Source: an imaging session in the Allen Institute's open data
# A drop of water quiets a patch of motor cortex into the next trial

In this mouse, a patch of motor cortex paid for each success with several seconds of quiet. One of its neurons had been wired to a motorised water spout. That neuron was normally active together with a group of neighbours, and when one of their shared bouts brought water, the group fell quiet within a second. The next trial began about three seconds later, and the cells usually barely answered it. In the harder second half of the session, the same trial start drew a large response if the previous trial had failed.

One cell stood out by joining the lull late: the neuron that controlled the spout. It went on bursting for about three seconds after the reward, often just after a lick, when its activity could earn nothing. Over 23 minutes it showed no convincing sign of learning. The session is therefore a view of the raw material for learning: an existing ensemble, tied to movement, whose readiness depends on how the last trial ended.

## The circuit and the task

The cells lay 125 µm deep in primary motor cortex, at the top of layer 2/3, in a five-month-old male. They carried the red calcium indicator jRGECO1a, which in these mouse lines is found mainly in excitatory pyramidal neurons (Dana et al., 2018, PMC6181368). The mouse had also received a virus aimed near the locus coeruleus, the source of cortical noradrenaline. The signals here look like those of separate cortical neurons and are treated as such, although no image was available to confirm it.

Thirty hand-picked cells were followed at 19 frames per second. Activity below means fluorescence as a percentage above each cell's slowly changing resting level. "The population" is the average of the 29 cells that had no control over the spout.

Each trial began with the spout pulling back and a tone. The brighter the one "conditioned" neuron became, the faster the spout stepped towards the mouth, with a delay of about a tenth of a second. If the spout arrived within ten seconds, a lick released water. Otherwise the trial was a miss. After a reward, but not after a miss, the next trial waited for the neuron to quieten briefly.

The session had two main parts. On the short track the spout had to travel 6 mm, and 44 of 67 trials were rewarded. On the long track it had to travel 15 mm, and 25 of 53 were rewarded. By then the threshold for moving the spout had been lowered so far that it crept forward about one step per second even when the cells were idle, against the 22 steps needed. Just under two minutes of activity were also recorded before the neuron had any control.

## The conditioned neuron belongs to a movement-linked ensemble

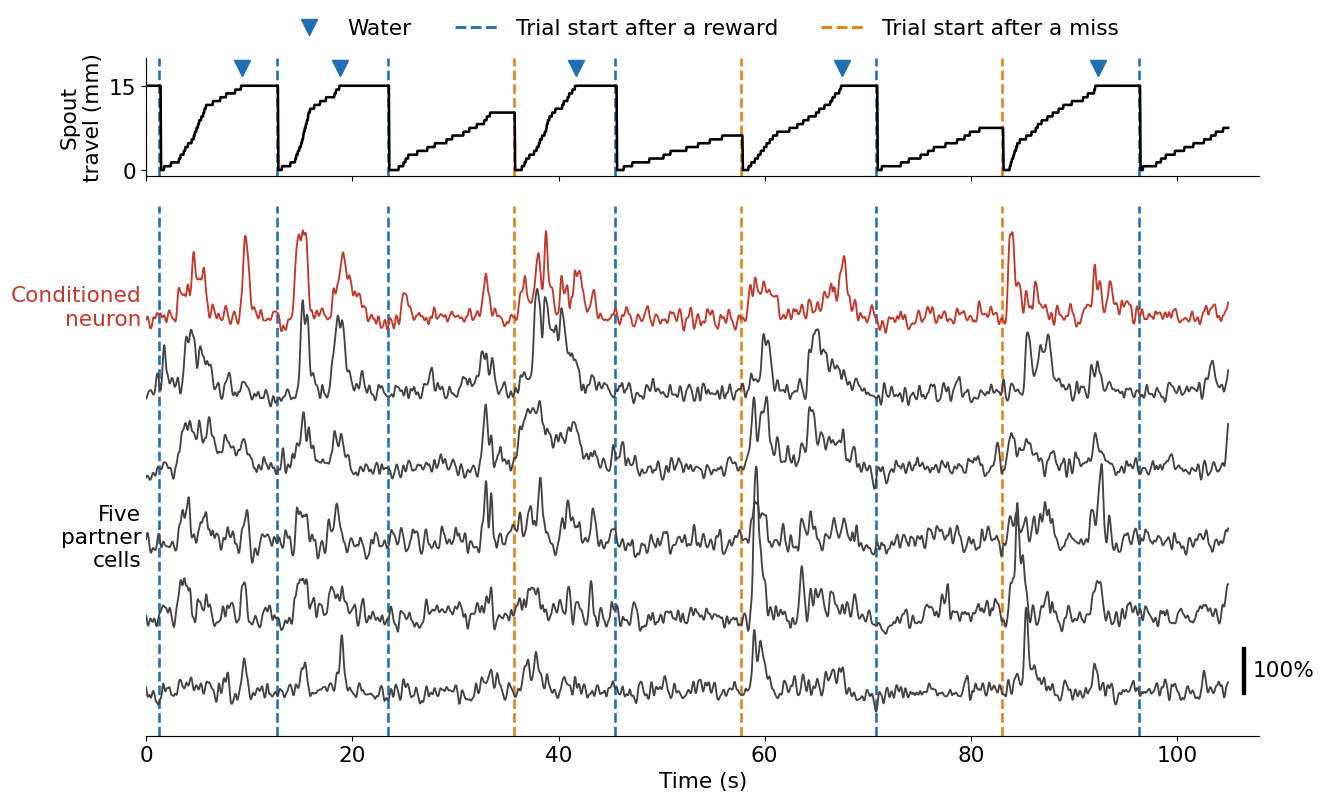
The traces show 105 seconds on the long track. The conditioned neuron produced sharp bursts, about half a second wide, at roughly 11 per minute. Most rode on longer bouts of activity shared with other cells. Five frequently active cells, called its partners here, each correlated with it at 0.50 to 0.60. A single shared pattern carried 47% of the variance of all 30 cells, or 32% if weak and strong cells count equally. Twenty-five of the 30 were more active than chance in the second before water.

When a bout arose away from a trial start, the conditioned neuron and its partners rose within about 0.1 s of one another. No sequence could be resolved, and the conditioned neuron did not lead. The other 29 cells predicted 42–56% of its variance in the half of the session not used to build the prediction.

The bouts went with movement. The brain shifted by a micrometre or two as they occurred, presumably because the mouse moved its body or jaw. These shifts correlated with partner activity at about 0.54 and alone accounted for 26–42% of the conditioned neuron's variance. On 55 of 69 rewarded trials the tongue was already touching the spout before it arrived.

Some of the sharing is probably optical. A dozen cells showed little beyond noise and a faint copy of the common signal, probably light from surrounding axons and dendrites. Yet once that background, brain motion and licking were allowed for, the conditioned neuron still correlated with its partners' average at 0.4–0.5, down from 0.62–0.70. The cells also had transients of their own, and no two traces shared enough frame-to-frame noise to be the same cell.

Movement-related activity is known to be widespread in the mouse brain and strongest in motor regions (PMC12779545). The probable mechanism here is a common input that accompanies active behaviour, perhaps amplified by local excitation. The spout was in effect reading the animal's bouts of activity through one cell.

## Water ends the bout and holds off the next one

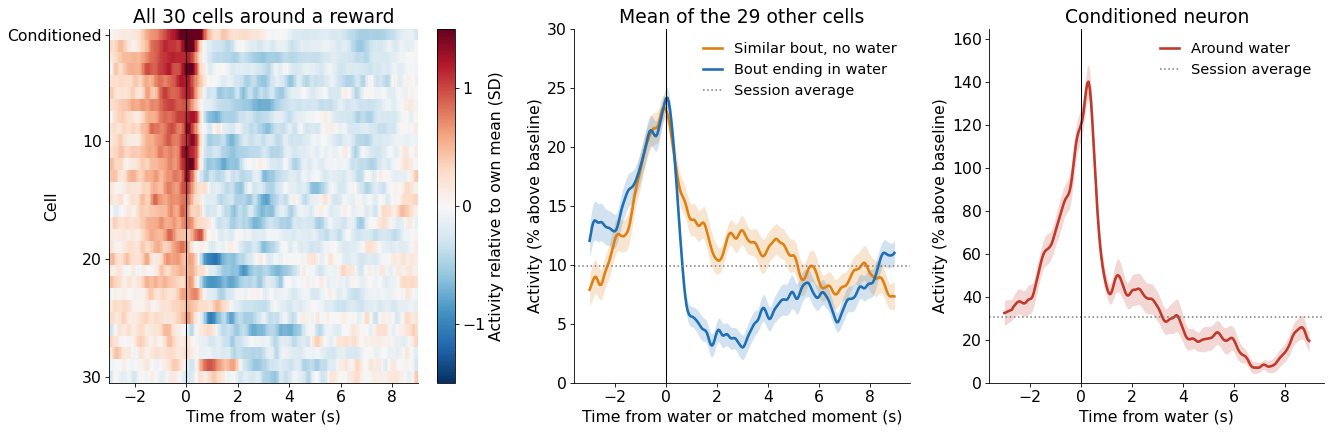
Population activity climbed for about three seconds before a reward, averaging 22% in the last second. That climb is partly guaranteed, because water only comes after the conditioned neuron has been active. What followed is not guaranteed. Activity peaked 0.08 s after the rewarded lick and had completed half of its fall by 0.5 s, slightly before the first run of licks ended at about 0.64 s.

From one to three seconds after water the population sat below 5%, less than half its session average of 10%. The partners dropped from 47% to 6%. Twenty-two of the 29 cells were significantly below their own averages, and the population fell on 65 of 69 rewards. The drop was nearly the same on the two tracks. Activity took about eight seconds to regain its average.

Every bout ends eventually, so the fair comparison is with bouts that rose in the same way but brought no water. Those relaxed only to 12%, against 4% after water (63 of each, p < 0.001; shading in the figures is the standard error), and the gap lasted about five seconds. Fatigue of recently active cells therefore does not explain the quiet. Fifteen episodes of licking without water were followed by activity of 8%, but they typically held only two licks, so water cannot be separated from the act of drinking it.

The cells need not have been actively inhibited. The partners fell to about the level they held during ordinary rest, 5–7%. What water did was make rest prompt and dependable. The likeliest mechanism is a switch from striving to consuming, which withdraws the movement-related drive. Local inhibition could contribute, but calcium signals cannot distinguish it from lost excitation. The brain also shifted by nearly a micrometre after each reward. Allowing for its position left a little over half of the gap, and small dips and rises in the dimmest cells deserve little trust.

The lull need not be typical of motor cortex. In a larger study of this task, population activity stayed elevated from the reward until the next trial (Daie et al., 2026, preprint, PMC12991118).

## The trial start rouses the circuit mainly after a miss

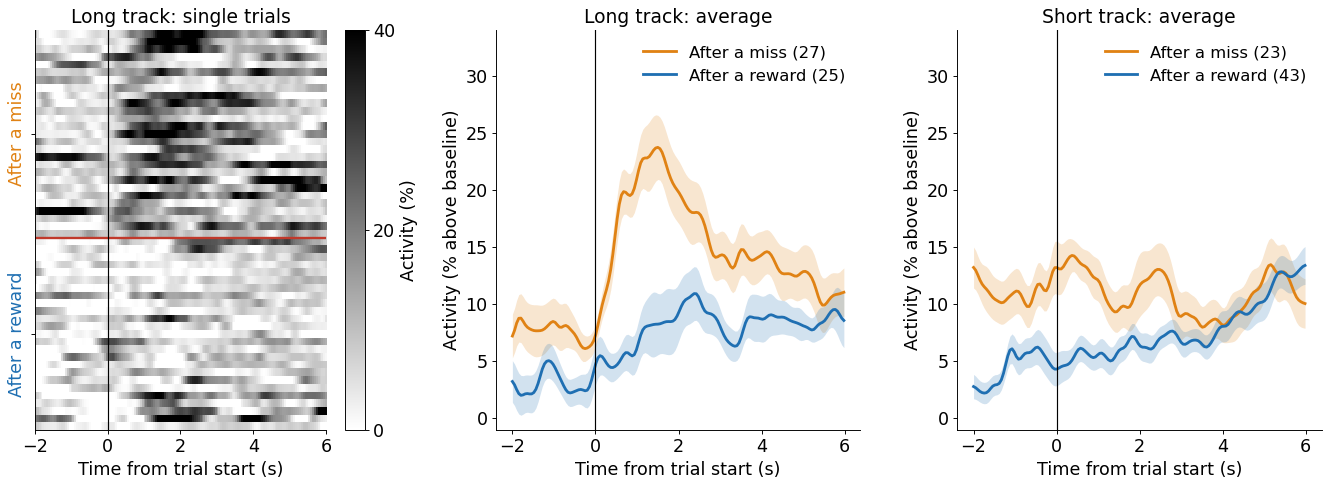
A new trial began a median of 3.2 s after water, well inside the lull. After a miss, at least 15 s had passed since the last drink. On the long track these two situations gave very different responses.

After a miss, population activity in the first two seconds averaged 20%, up from 7% just before. After a reward it averaged 7%, up from 3% (27 and 25 trials, p < 0.001). The partners reached 42% against 13%, and the conditioned neuron 52% against 27%. The difference was significant in 26 of the 30 cells, though the faint ones may simply reflect shared background. The population exceeded 10% on 23 of 27 starts after a miss and on 8 of 25 after a reward, so the lull was strong but could be broken.

The response after a miss was under way by 0.3 s, reached half height at 0.5 s and peaked near 1.5 s. It began just before the tone sounded at 0.38 s, which points to the withdrawing spout as the trigger. Ten responsive cells reached half height between about 0.35 and 0.9 s, with the conditioned neuron among the earlier ones, though their exact order is uncertain. This slow build looks more like the launch of a bout of behaviour than a brief sensory response.

Two dull explanations fail. The spout withdrew farther after a reward, at least 15 mm against about 8 mm, so the larger movement drew the smaller response. Nor was starting level the cause: among trials that began with a quiet population, the contrast was 21% against 7%, and equally quiet moments with no trial start and no recent water were followed by only 9%.

The animal's own movement probably is part of it. After a miss the brain shifted by about 0.9 µm in the direction typical of bouts, against almost nothing after a reward. Larger responses came with more brain movement (rank correlation 0.63), and allowing for the shift left about seven tenths of the difference. The spout was out of reach, so any licks at the air went unrecorded.

The short track limits the claim. Activity was again higher after a miss, 12% against 6%, but that gap existed before the trial began, and on average the start added nothing to it. The carry-over from the previous trial was present throughout, whereas a clear triggered response appeared only on the long track. The spout's withdrawal after a miss was longer there, and the circuit was more often idle when it came, on 20 of 27 starts against 9 of 23. The long track also came later, with a lower threshold, so the cause cannot be isolated.

My guess is that losing a slowly approaching spout rouses an idle, thirsty animal, whereas losing a spout just emptied means little to it. Noradrenaline is one candidate messenger, since locus coeruleus neurons that project to cortex carry signals about reward prediction errors (Su et al., 2026, PMC13754599). Nothing here measures it. Nor can this session separate a memory of failure from a reward simply wearing off.

## Success may undermine the next attempt

The conditioned neuron shared the ensemble's weak start after a reward, so the lull may have a price. On the long track the spout made 8.7 steps in the first three seconds after a miss and 6.4 after a reward (p = 0.05). When the population's opening response was in the upper half of its range, 19 of 26 trials were rewarded. When it was in the lower half, only 5 of 26 were. This is largely built into the task: the population rose with the conditioned neuron, whose own opening activity split the outcomes almost as well, 18 against 6.

Outcomes tended to alternate, most strikingly in the stretch shown in the first figure. The mouse succeeded on 59% of long-track trials that followed a miss and on 32% of those that followed a reward. This is suggestive only (p = 0.06), and the short track showed a weaker version, 74% against 60%, that was well within chance.

If the effect is real, the likely mechanism is a mismatch of time scales. The task restarts in three seconds, while the circuit takes five to eight to recover. Some misses may therefore reflect recent drinking more than any lack of skill.

## The conditioned neuron joins the lull late

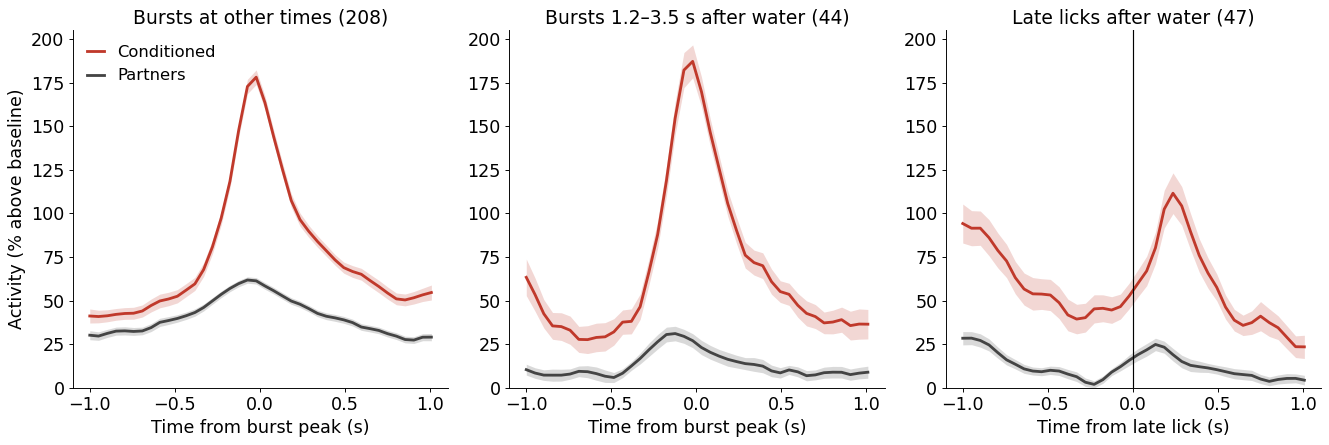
The conditioned neuron parted from its neighbours at the moment of reward. It peaked 0.34 s after water, about a quarter of a second later than the population (95% interval 0.21–0.31 s). From one to three seconds after water it averaged 42%, above its session mean of 31%. It was the only one of the 30 cells significantly elevated in that period. Then it too fell quiet, as the second figure shows. From four to eight seconds after water, with the next trial under way, it averaged 16% and burst only about four times per minute.

Before that, it burst again 1.2–3.5 s after 40 of the 69 rewards. These late bursts were as large as its others, with median peaks of 161% and 143% respectively, and they came at a higher rate, about 17 per minute against 10. What differed was their company. During ordinary bursts the partners stood at a median of 54%, and during late bursts at 18%. The partners stayed near rest, below 15%, for 19 of 44 late bursts but only 2 of 208 others. The separation was clearest on the short track. It was also incomplete: on average the partners still gave a brief blip, but the seconds-long swell beneath it was gone.

Many late bursts were tied to the mouth. After 47 of the rewards the mouse paused and then touched the spout again, about 1.5 s after the water. The conditioned neuron peaked 0.24 s after this late lick. Its activity then averaged 77%, against 52% when the lick delays were swapped among rewards (p < 0.01), so it followed the lick itself and not just the time since water. The partners followed the lick too, more weakly, at 16% against 9%. The faint cells rose by only about two points, far too little for background light to explain the burst. A motion artefact in this one cell cannot be wholly excluded.

The neuron therefore seems to receive two drives. One is the slow drive of the ensemble, which water removes. The other is brief and related to the mouth. It reaches the partners as well, but in the conditioned neuron it can produce a full-sized burst without the first. Since the peak follows contact, I would guess at tongue withdrawal, swallowing or the touch of a wet spout. Whether dry licks at the approaching spout also excite the cell is unclear. Its activity rose after those that promptly brought water, but not after 45 that did not.

## The ensemble was there before the task, and it did not improve

Mice in this task usually learn within minutes. In the larger study, the conditioned neuron's activity rose 2.2-fold by the fortieth trial, more than that of the surrounding cells, and success rose with it (Daie et al., 2026). That did not happen here.

Before it had any control, the conditioned neuron averaged 30% and burst 11.6 times per minute. During the task it averaged 31% and burst 11.1 times per minute. The earlier period was not pure rest, since trial cues continued and for two thirds of it the spout moved independently of the cell and drew licks. In the 38 s with the spout still and no water the neuron was quieter, at about 20%, but shared bouts occurred even then. The pattern of which cells varied together before control resembled that in the task (correlations of 0.73 and 0.65 with the short and long tracks, against 0.91 between the tracks). The partners' relation to the conditioned neuron, measured beforehand, predicted 37–40% of its variance during the task.

The neuron's activity did not rise over the first 40 trials. Success on the short track fell from 17 of the first 20 trials to 9 of the last 20, and on the long track it stayed flat. Nor was its activity well timed to the trials overall. Replayed from arbitrary starting moments, it would have succeeded on 61% of short-track and 42% of long-track trials, against 60% and 45% when replayed from the true starts. This is a weak test, since trials filled most of the session.

One result points the other way. On the long track, the neuron's activity in the last second before water grew across trials (rank correlation 0.42, p = 0.04). However, its resting brightness fell by 31% over the session, against 12% in the other cells, perhaps from drifting focus. A dimmer cell needs a relatively larger burst to move the spout, which could produce that trend and could also explain part of the decline in success.

A plausible reason for the lack of learning is that this cell earned water from the start, leaving little early pressure to single it out. Fading thirst, the dimming signal and the change of rules are equally open explanations, and the mouse's earlier training is unknown. What this one session suggests is that a neuron's usefulness as a controller can change from one trial to the next with no lasting change in its activity, as the circuit around it is quieted by water and roused again by the next trial that follows a miss.

